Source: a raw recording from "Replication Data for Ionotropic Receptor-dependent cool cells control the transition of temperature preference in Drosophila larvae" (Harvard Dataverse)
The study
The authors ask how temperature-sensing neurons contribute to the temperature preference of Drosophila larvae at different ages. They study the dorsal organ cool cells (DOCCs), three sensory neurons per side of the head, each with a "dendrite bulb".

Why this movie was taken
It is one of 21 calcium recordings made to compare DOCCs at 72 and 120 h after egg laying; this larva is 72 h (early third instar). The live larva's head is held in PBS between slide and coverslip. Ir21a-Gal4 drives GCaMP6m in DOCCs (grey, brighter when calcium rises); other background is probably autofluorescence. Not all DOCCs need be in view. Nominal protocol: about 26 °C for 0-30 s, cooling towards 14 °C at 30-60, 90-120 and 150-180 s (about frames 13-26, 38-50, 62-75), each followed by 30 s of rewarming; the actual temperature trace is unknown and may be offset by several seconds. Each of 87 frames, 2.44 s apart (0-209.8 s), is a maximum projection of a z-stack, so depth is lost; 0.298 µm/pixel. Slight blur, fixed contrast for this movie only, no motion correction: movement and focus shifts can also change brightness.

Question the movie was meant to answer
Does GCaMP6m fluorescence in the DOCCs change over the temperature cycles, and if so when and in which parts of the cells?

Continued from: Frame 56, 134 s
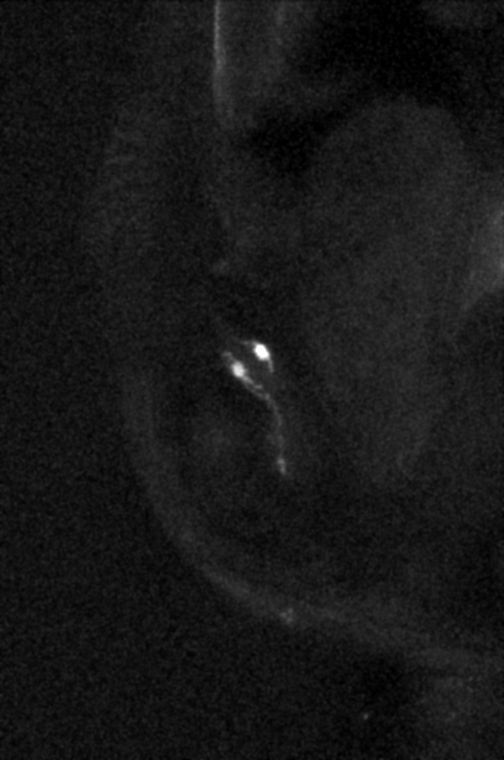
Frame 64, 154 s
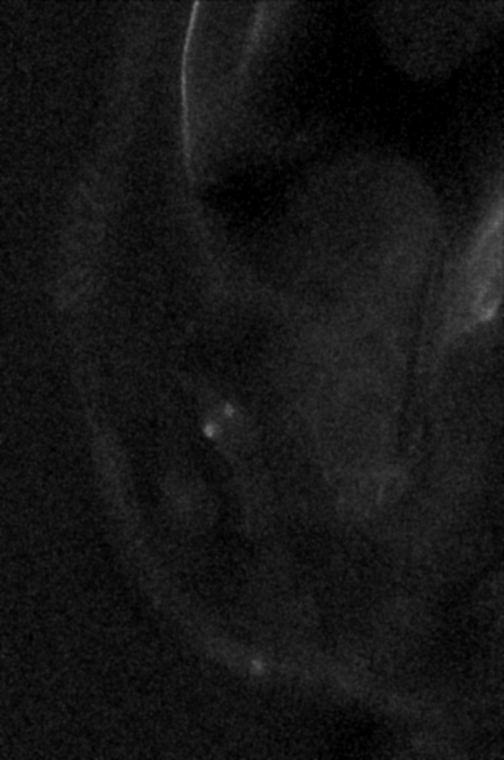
The cool cells on this side switch off during the second rewarming, as expected if warmth closes their cold-gated channels and calcium is cleared. Both somata fade progressively, with the steepest loss from 137 to 144 s. The dendrite and its bulb dim over the same period and are essentially gone by 151-154 s, leaving two weak spots beside a faint rounded body, much like the early baseline but dimmer in the first cell. The head drifts about 20 µm, but the pair keeps nearly the same spacing and orientation and the mouthparts do not dim, so falling calcium is the best explanation; depth may contribute.

The neighbour, the late-rising cell, starts brighter, meets the first cell's level at about 144 s and is the dimmer of the two by 151 s. Both pass half their brightness at about 140 s, so the clear head start it had in the first shutdown is not repeated, although its saturation could hide an earlier fall. Weaker cold drive or faster clearance could explain its steeper drop.

No third response is visible by 154 s, about 4 s into nominal cooling, which fits the earlier onset delays.

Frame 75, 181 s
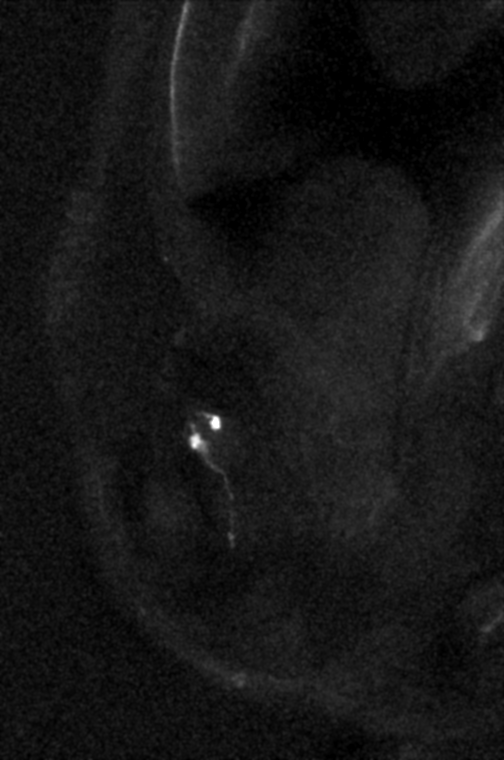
The two cool cells respond to the third nominal cooling in the same order as before, showing that the response is repeatable. The first soma goes from dim to near saturation between 159 and 163 s; at 161 s only the soma and the start of its dendrite are lit, and the dendrite reaches its terminal swelling a volume later. The second soma stays dim through 171 s and becomes near-saturated by 176 s. The head shifts about 8 µm around the first onset but only a few micrometres around the second, and nearby tissue barely changes, so cold-driven calcium entry fits better than focus.

A strand of the opposite organ, just inside the view, is barely visible at 156-159 s and about doubles by 163-166 s, so both sides switch on together, as a shared cold stimulus predicts.

The lag is again roughly 12 s, strengthening the idea of a stable difference in threshold or drive. The first cell's onset again comes about 63 s after its previous one, as it did in the second cycle, so the real temperature cycle was probably slightly longer than the nominal 60 s, and the later onset need not mean adaptation. The first soma and the bulb do reach a lower plateau than before, through bleaching, a different temperature or adaptation.

The second cell again adds little to the visible dendrite. Strands from both cells converge on the opposite side, probably axons. Both remain active at 181 s, with rewarming just due.

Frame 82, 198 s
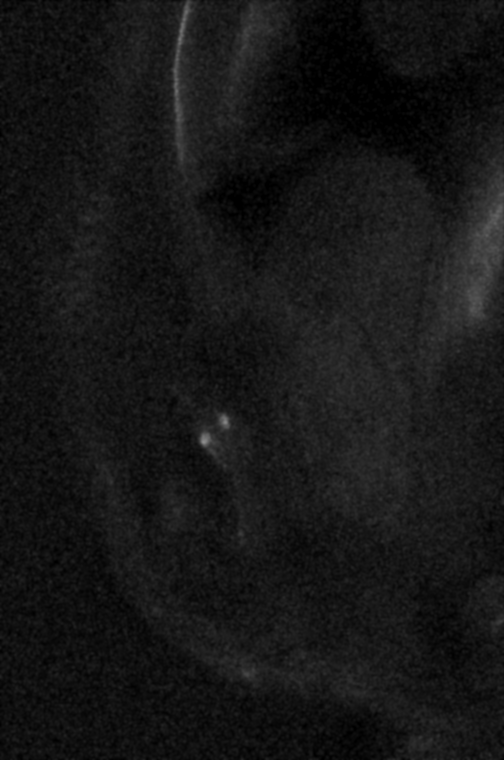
Rewarming quiets both cool cells for a third time, as expected if warmth closes their cold-gated channels and calcium is then cleared. The pair holds strong signal through 185 s. Between 185 and 190 s the second cell loses its saturated core, and by 195-198 s it has gone from the brighter of the two to slightly the dimmer. The first cell declines more gradually. The late-rising cell thus again loses signal faster, fitting weaker cold drive or quicker clearance, though saturation hides the true peaks. The opposite organ's strand at the edge of view also fades from about 190 s, so shutdown, like onset, looks bilateral.

The dendrite and its terminal swelling fade from about 190 s and are barely traceable at 198 s, while both somata remain visible, perhaps because the thin process clears calcium faster or simply falls below detection sooner. The head drifts only about 3 µm and the pair keeps its spacing, so calcium loss explains most of this; slight defocus at 198 s may exaggerate the last step.

Decline begins only 5-10 s into nominal rewarming, earlier than before. The first cell has stayed bright for about 29 s, against 46 and 42 s in the first two cycles. Other 72 h larvae under the same protocol also gave their shortest response last, so a property of the temperature programme or a general adaptation is more likely than a quirk of this larva.

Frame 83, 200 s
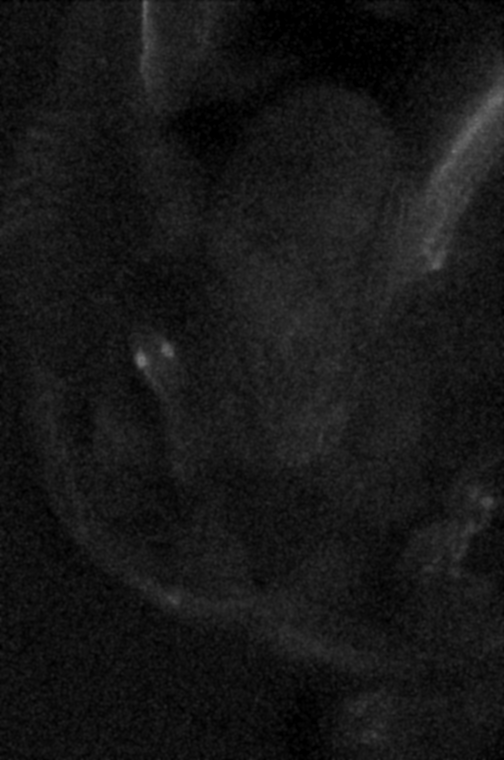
The cool cells on both sides of the head now look quiet about 20 s into nominal rewarming, as expected if their cold-gated channels have closed and calcium has mostly been cleared. On this side, both somata stay well below their cold-phase brightness with little further drop since 198 s, and the dendrite and its terminal swelling are barely traceable.

The head shifts about 25-37 µm in one volume, more at the front edge than at the mouthparts, so the head is bending as well as sliding, probably by muscle contraction. The pair keeps its roughly 8-9 µm spacing with a slight rotation. The somata stay dim after this move, which makes the defocus I suspected at 198 s a less likely explanation for their low signal.

The movement also brings more of the opposite organ into view. Its spot and beaded strands are faint, weaker than during cooling at 120 s, consistent with the fading already seen in its strand at the edge of view, although its depth may differ.

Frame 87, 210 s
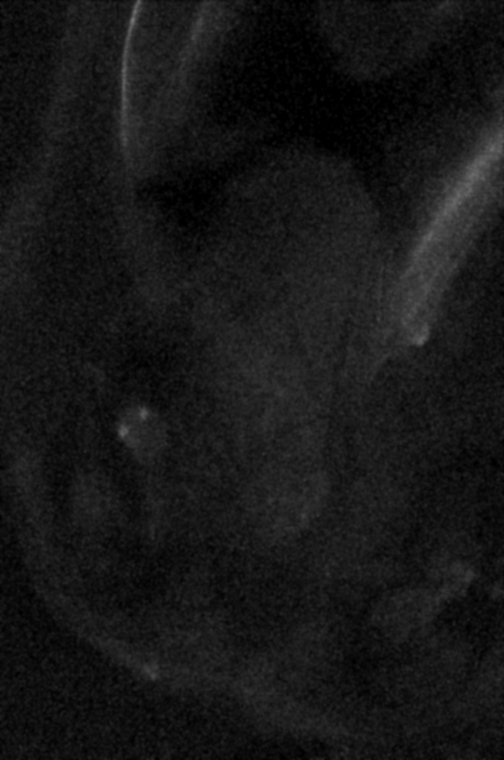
The cool cells end the recording near their warm resting state, about 30 s into the last nominal rewarming, as expected if their cold-gated channels have closed and most of the extra calcium has been cleared. Both somata fade modestly further from 200 to 210 s, and only a faint trace of dendrite remains. The head drifts about 22 µm, mostly after 202 s, but the pair keeps its roughly 9 µm spacing; blur may add to the dimming. The opposite organ's spot also fades into a diffuse patch, where calcium loss and focus cannot be separated.

A faint rounded body, about 15 µm across, again stands out with the two spots at its edge, much as at baseline. It is probably part of the dorsal organ ganglion, in which the spots are two small DOCC somata; the bulbs are the swellings at the far end of the dendrite.

Overall, calcium signal rose in both somata and the dendrite with its bulb during each cooling, one cell leading by about 10-12 s, and fell after each rewarming.

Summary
Dorsal organ cool cells (DOCCs) are bipolar sensory neurons. In other work, cooling excites them through Ir21a, Ir25a and Ir93a, so calcium rises; warming quiets them (PMC4851551, PMC5052030). Here two neighbouring DOCCs began as two weak spots on a rounded body, probably small somata in the dorsal organ ganglion. The first cell became bright at 34 s, and a dendrite of just over 30 µm lit up to a small double swelling, probably its bulb. The second joined at 46-49 s. Both faded between about 73 and 95 s, after nominal rewarming.

The same order repeated. The first cell rose at 98 s and the second at 107-110 s, with the steepest fall at 137-144 s. In the third cycle they rose at 161 s and 173-176 s and fell from about 185-188 s. By 210 s only weak spots and a trace of the process remained.

The opposite organ was lit at 32-76 s whenever in view and at 120-132 s, where it showed three probable somata. One of its strands brightened with the first cell at 34 s and again at 163-166 s, and faded from 190 s, so the response looks bilateral. Muscle contraction probably drove the repeated head jumps.

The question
Yes: GCaMP6m fluorescence rose and fell in all three cycles. Onsets came about 4, 8 and 11 s into nominal cooling for the first cell and 16-23 s for the second. Signal stayed high past the switch to rewarming, then fell. It changed most in the two somata, and also in the dendrite, its terminal bulb and probably the axon strands.

The movie answers this partly. That and when fluorescence changed is clear for two cells, best at 34-54, 95-110 and 159-176 s (rises) and 78-95, 134-154 and 185-198 s (falls). Amplitude in the somata is not, because they saturate. A third cell on this side is only suggested, by a patch and a second strand beside the first soma, and the link to actual temperature rests on nominal times.

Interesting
First, one cell leads the other by about 10-12 s in every cycle. Other work describes two quick A-type DOCCs and one slower B-type with less Ir93a (PMC11459462), so the follower may be the B-type, which could widen the range the organ encodes. I am fairly sure of the order, less of the type: B-type cells are usually the most anterior, and this follower lies behind its neighbour in the projection. Slow ramps with recorded temperature, plus Ir93a staining of the same cells, would test it.

Second, at 98 and 161 s the first soma was already bright while the far dendrite and bulb were still near baseline; they lit up one volume later. Cold-evoked voltage changes occur in the bulb (PMC5052030), so a soma that seems to lead is unexpected. Scan order within each z-stack, or a small signal in a thin process, could produce this. I am unsure. Fast single-plane imaging of bulb and soma together would decide.

Third, the third response starts later in nominal time and lasts less: the first cell stays bright for about 29 s, against 46 and 42 s. Its onsets are spaced a regular 63 s, and three other 72 h larvae also respond later and most briefly in the third cycle, so the real temperature programme may explain much of it. Adaptation or bleaching remains possible. Measured temperature, more cycles and varied rest intervals would separate these.

